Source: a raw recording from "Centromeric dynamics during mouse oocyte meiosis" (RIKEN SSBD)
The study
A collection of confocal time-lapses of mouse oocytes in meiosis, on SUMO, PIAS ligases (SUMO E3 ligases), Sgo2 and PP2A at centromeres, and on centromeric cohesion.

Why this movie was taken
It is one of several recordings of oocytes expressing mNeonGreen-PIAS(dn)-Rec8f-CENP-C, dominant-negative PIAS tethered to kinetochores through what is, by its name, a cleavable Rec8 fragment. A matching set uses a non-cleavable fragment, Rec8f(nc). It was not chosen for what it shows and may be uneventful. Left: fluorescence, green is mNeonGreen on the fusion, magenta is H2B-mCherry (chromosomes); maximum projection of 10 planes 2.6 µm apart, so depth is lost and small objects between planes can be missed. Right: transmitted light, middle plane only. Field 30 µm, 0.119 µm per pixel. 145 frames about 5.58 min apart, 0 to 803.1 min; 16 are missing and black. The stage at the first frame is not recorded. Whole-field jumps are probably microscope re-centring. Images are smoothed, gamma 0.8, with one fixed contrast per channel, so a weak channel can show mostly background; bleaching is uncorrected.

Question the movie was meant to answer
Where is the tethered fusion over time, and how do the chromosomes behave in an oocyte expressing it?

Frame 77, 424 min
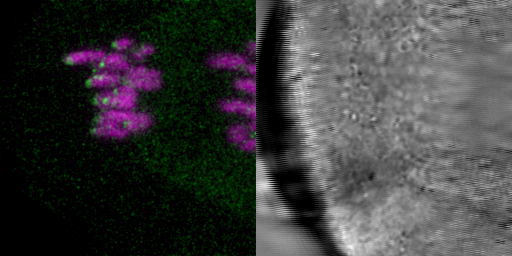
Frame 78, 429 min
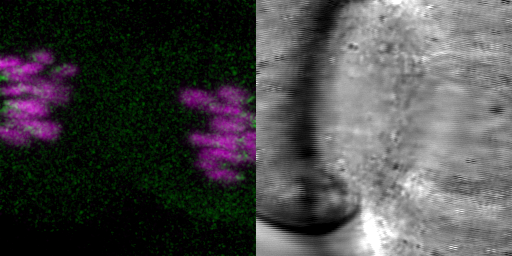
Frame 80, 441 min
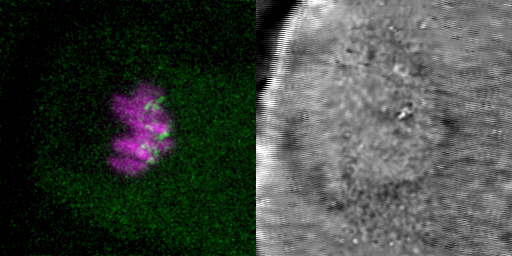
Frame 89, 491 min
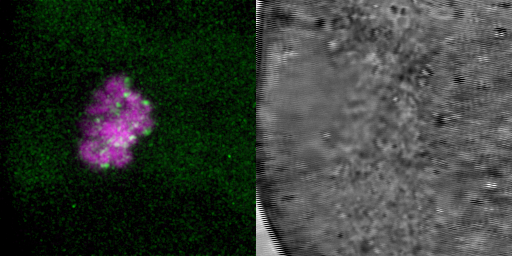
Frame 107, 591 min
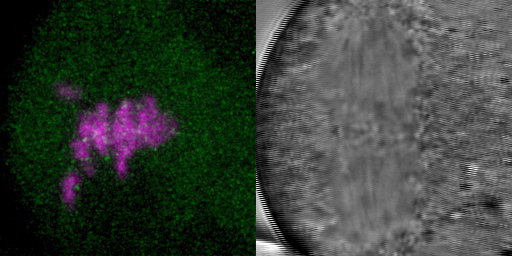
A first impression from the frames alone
Fusion foci outlast anaphase I by about an hour, then fade as the chromosomes disperse. Seen: distinct foci line the retained set at 441-491 min, weaken at 502 min and are hard to find by 524-547 min, while the cytoplasmic fusion signal is at least maintained. Established: separase acts at anaphase onset, so simple cleavage should release the fusion then, unless protection holds. Inference: late deprotection and cleavage, CENP-C turnover, competition from the rising soluble pool, or less overlap as chromosomes spread. The close timing with dispersal makes the last worth excluding before any claim of cleavage.

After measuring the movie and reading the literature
Centromere tag drops late, even when uncuttable
In mouse eggs a protein tethered to centromeres stays on for over an hour after the first division and then dims as the chromosomes spread out; it also dims when its linker should be uncuttable, but less deeply, so cutting alone does not explain the fade and may still add to it.

First, what is missing or went against us. An independent kinetochore tag, photobleaching recovery and two-colour linker tags do not exist here, so mechanism is untested. A repeat comparison showed deeper loss in all 3 cleavable movies than in all 3 non-cleavable ones, which speaks against a purely cleavage-independent fade.

Oocytes must hold sister centromeres together between two divisions. These movies tether dominant-negative PIAS to kinetochores through a Rec8 fragment that, by its name, can or cannot be cut by separase. In cleavable oocyte L36 the first reader saw foci outlast anaphase I and fade as chromosomes dispersed.

That is confirmed. Foci line the retained set through frame 90 and weaken over frames 91-95. Relative to late metaphase I, foci signal was 0.93 at 15-45 min after anaphase, 1.25 at 55-85 min and 0.38 at 110-150 min. Red chromatin signal and local background did not fall with it, and injected spots were recovered. Simulated maximum projection preserved spot sums, so projection does not produce the loss of foci; it can inflate diffuse signal on compact chromatin 1.2-1.7 fold, so total-green gains are unreliable.

A late fall is seen in 6 of 6 movies by foci signal (images). After dividing by red it is clear in 5 of 6, including 2 of 3 non-cleavable movies (L5 0.56, L11 0.53); non-cleavable L10 is weak (0.85, two peak frames). Half-fall times overlap: 95, 89 and 88 min in cleavable movies, 106, 89 and 117 min in non-cleavable ones. The late fade therefore has a component that does not need cleavage, if the construct labels are right.

But loss is deeper with the cleavable linker: foci/red post/peak is 0.24, 0.41 and 0.36 against 0.85, 0.56 and 0.53. With three against three, chosen after the fact, this is suggestive only. Two cleavable oocytes, L20 and L33, already lose about half by 15-45 min, as expected for anaphase cleavage; L36 does not. Late cleavage in L36 remains plausible because centromeric Rec8 is reported protected until late telophase I (PMC8629431), the nearest opened paper.

A rise above the metaphase I level is not general: clear in foci for 2 of 6 movies. A kinase-controlled change in CENP-C, PIAS or chromatin binding is inference.

The probable source, Ding et al. 2018, could not be read, and its Figure 4A-C may plot this curve. The result is real, its cause is mixed, and its value is mainly a caution: fading of a cleavable tether is not by itself evidence of cleavage.

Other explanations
1. Late separase cleavage as the main cause in L36: about 35%. For: L36 keeps 0.93 of foci signal at 15-45 min and only then falls to 0.38; non-cleavable movies stop at 0.43-0.80; centromeric Rec8 is reported protected until late telophase I, then cleaved (PMC8629431). Against: L5 and L11 also fall by nearly half at a similar time; the other two cleavable movies lose about half early.
2. Early cleavage at anaphase: in L20 and L33 foci at 15-45 min are 0.53 and 0.46 of the late-MI half, against 0.89 and 0.92 in non-cleavable L5 and L11 (L10 not measurable). Likely (about 60%) in those two; L36 (0.93) is the exception, 1 of 3. Cause of the exception unknown: inefficient cleavage, expression level or mislabelling.
3. Spreading or overlap as main cause: under 10% for foci (injection, projection simulation, red control).
4. Maximum projection: does not change spot sums, but inflates diffuse signal in compact chromatin 1.2-1.7 fold in simulation, so part of the total-green and diffuse rise and fall may be projection.
5. Masking by a rising soluble pool: about 5%; background unchanged during the fall.
6. Bleaching: under 10% for a fall completed in 20-40 min; it may contribute to the MI decline.
7. Depth, focus or red bleed-through: under 10%; red does not follow green.

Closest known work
Nearest opened: PMC8629431 (passages): mouse oocyte centromeric Rec8 is protected until late telophase I and then cleaved. Same cell and time window; differs because it concerns cohesin itself, and part of our fade occurs with the non-cleavable linker. Left as new: that cleavage-independent part, in a CENP-C-tethered fusion.
PMC12436617 (passages opened): separase is active for a short window at meiosis I, followed with a chromosome-localised Scc1 cleavage sensor. Same design idea; no PIAS-Rec8f-CENP-C dynamics in the passages read.
PMC8013787 (passages opened): deprotection at meiosis II; no matching tether found in the passages read.
Ding et al. 2018 (not opened, no PMC copy found): probable source; cited as showing that SUMO and PIAS are needed for cohesin maintenance after anaphase I. From memory only, a lead: PIAS and SUMO2/3 enriched near centromeres in late anaphase and telophase I.
PMC7438335 (abstract only): Drosophila BAF leaves chromatin on mitotic entry by phosphorylation and rebinds at exit; same kind of cycle, other protein.
PMC10721191 (abstract only): CENP-C dynamics in Drosophila oocyte prophase; different stage.

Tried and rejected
Whole-movie counts merged both sets and were replaced by border-excluded, anaphase-aligned sets. The first half-fall timing used fixed windows that partly built in the agreement; it was repeated with the peak searched over 20-200 min. My earlier claim of a general telophase rise is withdrawn: foci exceed the MI level clearly in 2 of 6; after dividing by red, the bootstrap interval for peak/early excludes 1 in 3 of 5 movies (L20, L33, L5) but not in L36 or L11; and simulation shows that projection can inflate diffuse signal 1.2-1.7 fold. My earlier claim that L11 falls as much as the cleavable movies holds for total green/red (0.36) but not for foci/red (0.53). L20 total green never clearly exceeds half its MI value (1.09). Some MI noise floors could not be computed for lack of free cytoplasm. Bootstraps treat neighbouring frames as independent, so their intervals are too narrow.

